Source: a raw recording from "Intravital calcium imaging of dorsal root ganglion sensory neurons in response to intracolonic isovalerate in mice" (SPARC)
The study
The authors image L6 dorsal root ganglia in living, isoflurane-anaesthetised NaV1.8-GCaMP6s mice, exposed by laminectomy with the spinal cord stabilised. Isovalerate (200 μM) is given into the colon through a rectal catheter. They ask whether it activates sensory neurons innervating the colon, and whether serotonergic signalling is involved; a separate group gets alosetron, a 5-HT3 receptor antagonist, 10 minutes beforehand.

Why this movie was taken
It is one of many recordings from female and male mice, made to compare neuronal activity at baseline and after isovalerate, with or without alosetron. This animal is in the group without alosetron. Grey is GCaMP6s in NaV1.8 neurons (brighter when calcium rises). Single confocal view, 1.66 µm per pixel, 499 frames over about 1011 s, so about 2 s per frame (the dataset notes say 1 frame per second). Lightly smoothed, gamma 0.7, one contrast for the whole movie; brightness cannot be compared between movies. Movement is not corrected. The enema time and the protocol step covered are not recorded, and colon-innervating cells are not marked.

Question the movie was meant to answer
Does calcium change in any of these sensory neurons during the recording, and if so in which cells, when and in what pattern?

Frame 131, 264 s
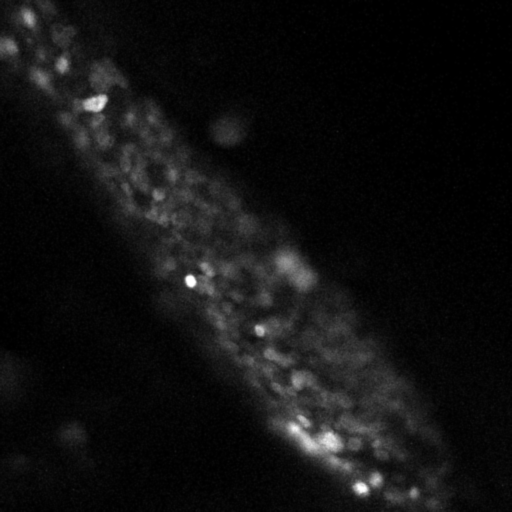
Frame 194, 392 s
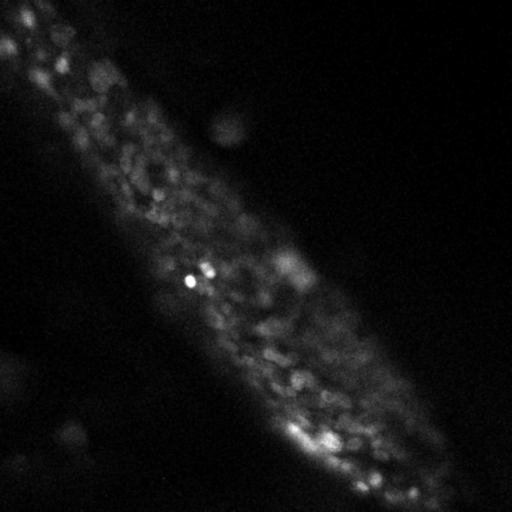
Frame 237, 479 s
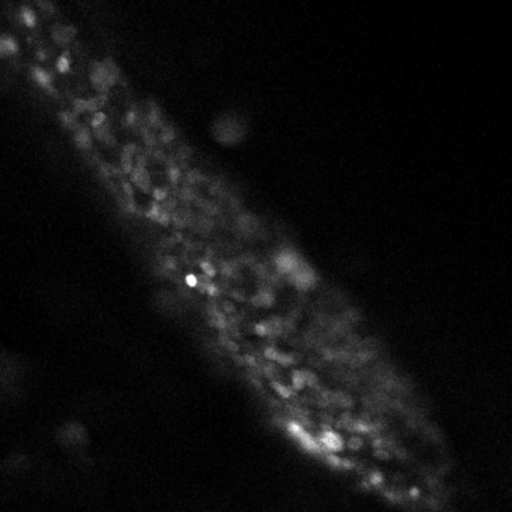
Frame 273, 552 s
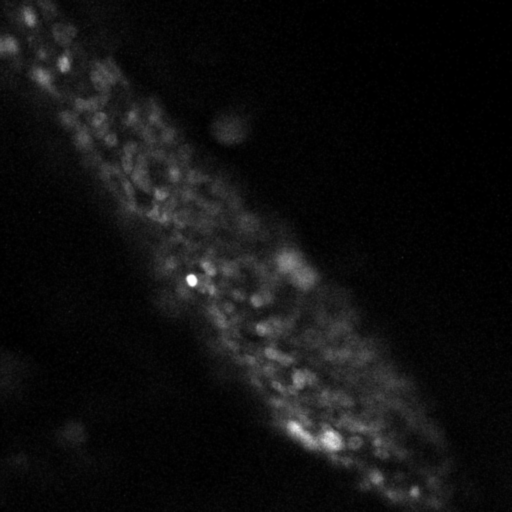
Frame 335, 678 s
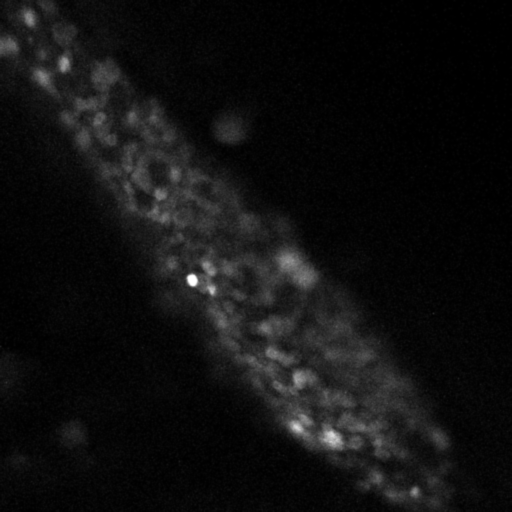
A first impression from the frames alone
A small scattered set of L6 neurons repeatedly fires together without any recorded stimulus pulses. Seen: the same few somata, separated by up to about 200 µm with quiet cells between them, rise within one or a few two-second frames at about 209, 225, 298, 408, 552, 721 and 796 s. The 721 and 796 s frames show the mid-ganglion soma and its partner up together, with patches of hazy tissue also raised. Known: sensory somata have no conventional synapses with one another in the ganglion, and coupling through satellite glia has been described in inflamed or injured ganglia. Inference: they share a peripheral field driven by something intermittent, such as organ contraction or a mucosal signal, because contact coupling should favour adjacent cells. The background predicts a response after isovalerate, not a recurring unit that starts by 209 s.

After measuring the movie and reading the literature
Scattered sensory neurons repeatedly fire in unison
In one living mouse, four sensory nerve cells spread through a spinal ganglion lit up together, within about four seconds, in 8 of the 15 bursts examined; a similar group was clear in one of five other animals, and what drives it was not recorded.

What drives these events could not be tested: no organ was monitored, no cell labelled, no vessel imaged, and the enema time is unknown.

What is seen is solid but small. Sensory neurons in a dorsal root ganglion are usually treated as independent lines, each reporting its own patch of the body. In this female mouse, 4 of 51 sufficiently active L6 neurons instead behave as a unit. Of 15 event times chosen from these cells, all four rise together in 8, at least three in 10, and only two in 5. The cells lie up to about 200 µm apart, with quiet cells between. Only 9 of 1,272 pairs passed correction, all within this group and a weaker fifth cell, and the same pairs stood out in both halves. A harder test, jittering onsets locally and correcting across the whole ganglion without added smoothing, kept five of the six pairs. Movement at events was at chance.

Some results count against a strong reading. With a strict onset threshold no pair survived correction, although the same pairs still led. Two-cell coincidences were barely above chance. One event coincides with a small image jump. Of five other movies, only one, a male given alosetron, shows a clear group (11 of 189 pairs, up to 501 µm apart); the others give no convincing pair in the strict test and only hints in weaker ones, though they have few active cells.

The first reader's account needs correcting. The unit begins at about 138 s; the 209 and 298 s events involve only the tighter pair; the 'hazy tissue' is mostly defocused cells, except at 796 s.

The best explanation, inferred, is an intermittent drive from outside the ganglion, such as contraction of colon or bladder. Colorectal afferents are sparse and mostly scattered in L6. But membership is nested: A-B and C-D are closest in space and most correlated, so one uniform driver is too simple, and local coupling may contribute. Vessel-triggered firing and antidromic drive from the cord also remain open.

The nearest paper I opened, on clustered firing, describes adjacent cells in nerve-injured ganglia, never in sham mice. What is left as new is recurrence in the same separated cells where no nerve injury is recorded. The source paper itself could not be opened; the record and a review mention activity counts, not synchrony. Organ-driven co-activation would be physiologically ordinary. It matters because 'baseline activity' may partly be shared. Pressure recording from colon and bladder during imaging would decide.

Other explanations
1. Coupling inside the ganglion. For: the closest two pairs have the highest trace correlations. Against: B-C and B-D, 190-200 µm apart, coincide as reliably. Blocker not tested. About 0.13 for the whole group.

2. Vascular or sympathetic trigger inside the ganglion. For: laminectomy exposes the tissue, and published clustered firing is vessel-triggered. Against: published clusters are of adjacent cells in injured ganglia, never in sham. Vessels are not visible here, so untested. About 0.1.

3. Antidromic spinal drive. Would also give scattered synchrony; untested. About 0.12.

4. Movement, focus, scattered light or processing. Displacement at chance, stable somata flat, partners dissociate. One event, 238, coincides with a small jump. About 0.04.

5. Chance overlap. Rejected by circular shifts, held-out halves and jitter at 4-5 SD; the 8 SD test did not reach significance. About 0.01.

6. Isovalerate or enema response: a form of the peripheral drive; enema time is unrecorded, so neither supported nor excluded.

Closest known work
Nearest, opened: PMC12140901, clustered firing in mouse lumbar DRG in vivo. Same: several sensory neurons fire together sporadically without stimulus. Differs: adjacent neurons, nerve-injured ganglia, vessel-triggered, never seen in sham. What is left as new: the same separated cells recurring in an L6 ganglion with no recorded nerve injury, in 2 of 6 movies.

PMC6513768 (opened): ex vivo L6 imaging of colorectal afferents; sparse and scattered; evoked by distension, no spontaneous ensembles in the passages read.

PMC11017743 (opened): spontaneous activity in L4 by GCaMP6s; notes that imaging allows coordinated spontaneous firing to be examined, no such result in the passages read.

PMC13257258 (opened): review of the source study; basal activity, no synchrony in the passages read.

PMC5106201 (opened): stimulus-evoked DRG imaging; no synchrony in the passages read.

PMC9200837 (opened): bladder afferents; no DRG ensemble imaging in the passages read.

PMC9916822 (abstract only): dye coupling of DRG neurons to satellite cells around neighbours.

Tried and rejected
Could the processing have made it? The file is a single optical section in 8 bits, lightly smoothed and gamma-coded, with every frame kept; there is no projection or frame averaging known to me, but the original raw intensities were not seen. I undid the gamma and registered it, and the first analysis added a 1.5 px blur. Repeating without that blur kept the result. Blur of a few pixels cannot link cells 190-200 µm (over 110 px) apart. The ±1 frame window could inflate coincidences, but exact-frame matching strengthened the result (8 pairs). The 15 event times were chosen from these cells, so event counts describe them and are not an independent test; held-out halves and jitter are.

Rejected or negative: whole-ganglion synchrony was marginal (peak 12 versus 95th percentile 10, only at frame 104). The reader's rising hazy tissue is mostly slightly defocused somata, except at 796 s. The strict motion mask removed most of 6-2-141, so it was rerun without it.

